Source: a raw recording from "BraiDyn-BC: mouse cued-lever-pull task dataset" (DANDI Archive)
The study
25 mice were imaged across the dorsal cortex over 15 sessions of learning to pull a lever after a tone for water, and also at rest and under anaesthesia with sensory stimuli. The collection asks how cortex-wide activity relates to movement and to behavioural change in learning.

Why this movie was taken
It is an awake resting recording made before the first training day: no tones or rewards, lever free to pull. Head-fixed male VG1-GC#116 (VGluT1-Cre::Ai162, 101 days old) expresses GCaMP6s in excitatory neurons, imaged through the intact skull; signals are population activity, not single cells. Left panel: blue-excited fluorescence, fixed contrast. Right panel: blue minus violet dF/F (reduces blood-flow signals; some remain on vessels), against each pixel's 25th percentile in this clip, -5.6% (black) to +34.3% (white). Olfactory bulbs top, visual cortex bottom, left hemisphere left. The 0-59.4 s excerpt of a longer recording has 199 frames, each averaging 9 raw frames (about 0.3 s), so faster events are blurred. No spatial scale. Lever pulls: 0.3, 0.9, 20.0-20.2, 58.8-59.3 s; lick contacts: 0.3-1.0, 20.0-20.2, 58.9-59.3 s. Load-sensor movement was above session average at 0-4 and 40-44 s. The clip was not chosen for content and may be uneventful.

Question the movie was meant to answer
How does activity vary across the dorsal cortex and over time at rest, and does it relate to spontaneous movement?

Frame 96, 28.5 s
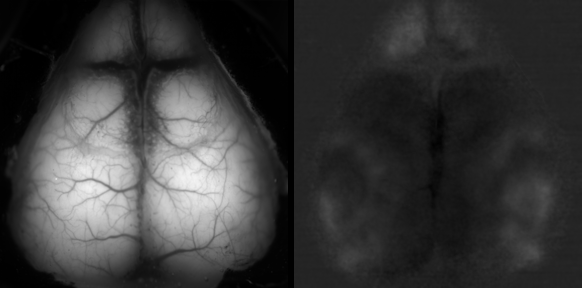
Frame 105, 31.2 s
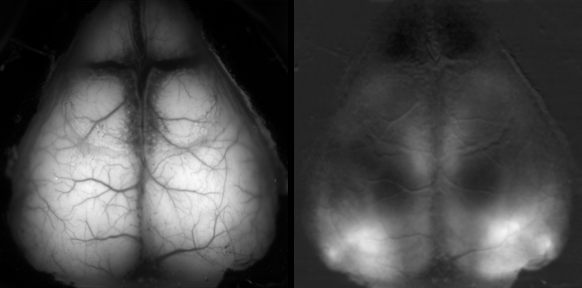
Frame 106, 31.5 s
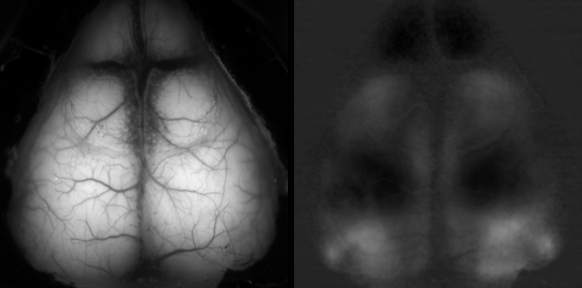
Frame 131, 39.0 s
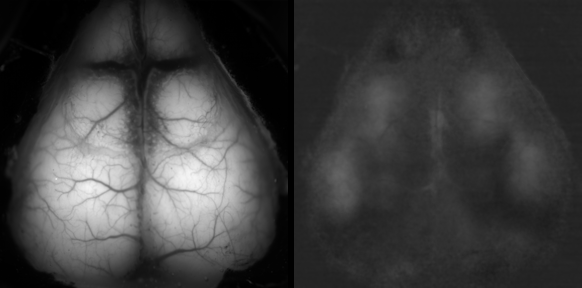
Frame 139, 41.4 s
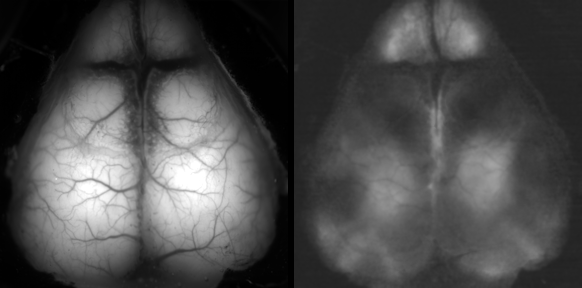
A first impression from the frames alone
Train of visual bursts about 1.2 to 2 s apart, with frontal activity and barrel troughs in between. Frames and notes: visual bursts peak near 29.7, 31.2, 32.4-32.7 and 34.5 s, with barrel lows near 30.3, 32.1 and 33.9 s and frontal bands at 32.1 and 33.9 s, all without pulls, licks or high load. A similar spacing appears earlier (visual peaks near 14.4 and 15.9 s, then a frontal band with barrel trough at 16.8 s). The barrel trough follows a visual burst by about 0.9 s at both 16.8 and 32.1 s. Inference: a slow quasi-rhythmic loop may carry activity between posterior and frontal cortex, perhaps in quiet or drowsy wakefulness, or it may follow rhythmic unmeasured behaviour such as eye or face movement. Four cycles are too few to prove rhythm.

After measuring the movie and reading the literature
Visual-cortex bursts followed by whisker-cortex dips at rest
In one quietly resting mouse, four brief bursts in the visual areas came one to two seconds apart, each followed about a second later by a dip in the whisker area; this resembles the known slow on-off activity of resting cortex, and the data do not show a signal looping between the back and front of the brain.

What could not be tested comes first: this file has no face or eye video, no EEG, and only averaged frames. State, movement and rhythm are therefore open.

The mouse rests in the dark with little body movement. Between 29 and 35 s its visual cortex, with a medial retrosplenial strip, lights up four times, at 29.7, 31.2, 32.4 and 34.5 s, by 13-24%. The bursts are bilateral, last about half a second, and are present in blue fluorescence alone. Their map resembles the same animal's response to a light flash under anaesthesia, but so does that of broader visual activity elsewhere in the clip.

After 4 of 4 bursts in the train, barrel cortex dips below baseline, lowest 0.9 s later in the unclipped blue signal; the displayed panel is clipped to black there. Across the clip, 7 of 10 visual peaks are followed by such a dip. For those 7 the fall is 4.4% (p 0.005), and for the 3 outside the train 6.2% (p 0.016). Brief events were chosen after seeing the clip; a looser definition showed no effect (p 0.23), and whole-trace correlation is weak.

An anterolateral frontal band is bright in 2 of 3 gaps, with no consistent lag to the bursts. A loop carrying activity from back to front is not supported, and three intervals cannot show a rhythm. Averaging to 0.3 s could also alias a faster one.

The pattern does not generalise as seen. One of three other resting movies has nine bursts with similar spacing, but there visual, barrel and frontal cortex rise and fall together, and the barrel fall from pre-burst level is not significant (p 0.18). The same mouse during the task has sharp visual bursts with no barrel dip.

Image shift first suggested hidden twitches. But structures outside the brain shift equally, and the shift follows the front-back balance of activity even under anaesthesia. Activity-biased registration is the likely cause, a caution for users of these data.

The best guess, about even odds, is irregular active/silent alternation of quiet wakefulness. The nearest paper opened is PMC5401891, with PMC9722264 for bursts and silence and PMC9653484 for the visual-retrosplenial network. PMC5648115 found no slow spectral peak awake, which counts against it. Unfilmed movement is the main rival; epileptiform events (PMC5604087) fit size but not location. The source paper, as searched, does not report the pattern. What remains new is the delayed barrel dip, in one minute of one mouse.

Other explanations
1. Unmeasured face, eye or whisker movement (about 30%). For: movement shapes cortex and the load signal supplied is only 2 s means. Against: nothing measured moves; the box is dark, making retinal flow a weak driver. Untested.
2. Interictal-like events of GCaMP lines (about 10%). For: >10% dF/F, bilateral, brief, 0.5-1 s refractory (PMC5604087). Against: those favour anterolateral cortex and are stereotyped; these are visual-medial and vary in size and shape. No LFP. The sharp frontal peaks in rec_16130717 are a better candidate.
3. REM/PGO-like occipital activation (about 3%): same regions (PMC9653484), but pulls or raised load occur about 10 s away on either side.
4. Artefact (about 5%). Blood-flow over-correction is rejected: dips are in blue alone; raw blue itself could still carry some blood-flow signal. Motion: the whole frame, including off-brain structures, shifts up to about 0.2 px with visual activity (r about -0.8). The same coupling in the anaesthetised mouse (r -0.94) and clustering near 0.1 px steps suggest activity-biased registration. It explains embossed vessel edges; that it is too small for broad 13-24% bursts is inference.
5. Chance spacing: not excluded.
Processing: 0.3 s averaging blurs lags (all are multiples of 0.3 s) and could alias a rhythm above 1.7 Hz into this spacing; raw 30 Hz data were not available. The per-pixel percentile baseline sets what counts as below zero but cannot make a timed dip. Clipping flattened the dips on display. Area averages hide single cells. The 59 s excerpt may not represent the session.

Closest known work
Nearest: PMC5401891 (opened), voltage imaging of global slow-wave motifs from anaesthesia to awakening, with a visual-to-motor motif that increases towards awakening; cites slow waves in resting wakefulness. Same: posterior-start events, active/silent alternation. Differs: voltage, coming out of anaesthesia, no barrel dip at about 0.9 s in the passages read.
PMC9653484 (opened): widefield calcium over sleep-wake; visual+retrosplenial and somatosensory are leading components; the occipital pattern also appears in wake. No train/dip sequence in passages read.
PMC9722264 (opened): bursts alternating with silence, possible also in awake rest; mostly sedated; includes Ai162 mice without epileptiform activity.
PMC5648115 (opened): 0.4-4 Hz anterior-posterior anticorrelation under ketamine/xylazine, altered awake; its 1.5 Hz peak is absent awake, which counts against a simple delta reading.
PMC5604087 (opened): epileptiform events; rival.
Left as new: only the delayed barrel dip after visual-retrosplenial bursts, in one mouse.

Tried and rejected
Movement from residual image shift: tightly coupled to bursts, but off-brain structures shift equally and the anaesthetised movie shows it too, so rejected as movement evidence.
Results against my reading: whole-trace visual-barrel cross-correlation has only -0.21 at +0.9 s (phase-surrogate p 0.30), and visual-frontal has no consistent lag. An earlier event definition gave no barrel effect (p 0.23); it dropped 15.9 and 32.4 s and included broad events. The 7 events were chosen as brief after seeing the clip, so the p values are optimistic; no independent clip of this mouse at rest was available. Interval regularity in rec_16130895: p 0.005 or 0.08 depending on assumed refractory time. Task movie: no dip. At the barrel dips the map is not clearly opposite to the whisker map (r about 0.05 at 32.1 s), because the frontal part is bright.

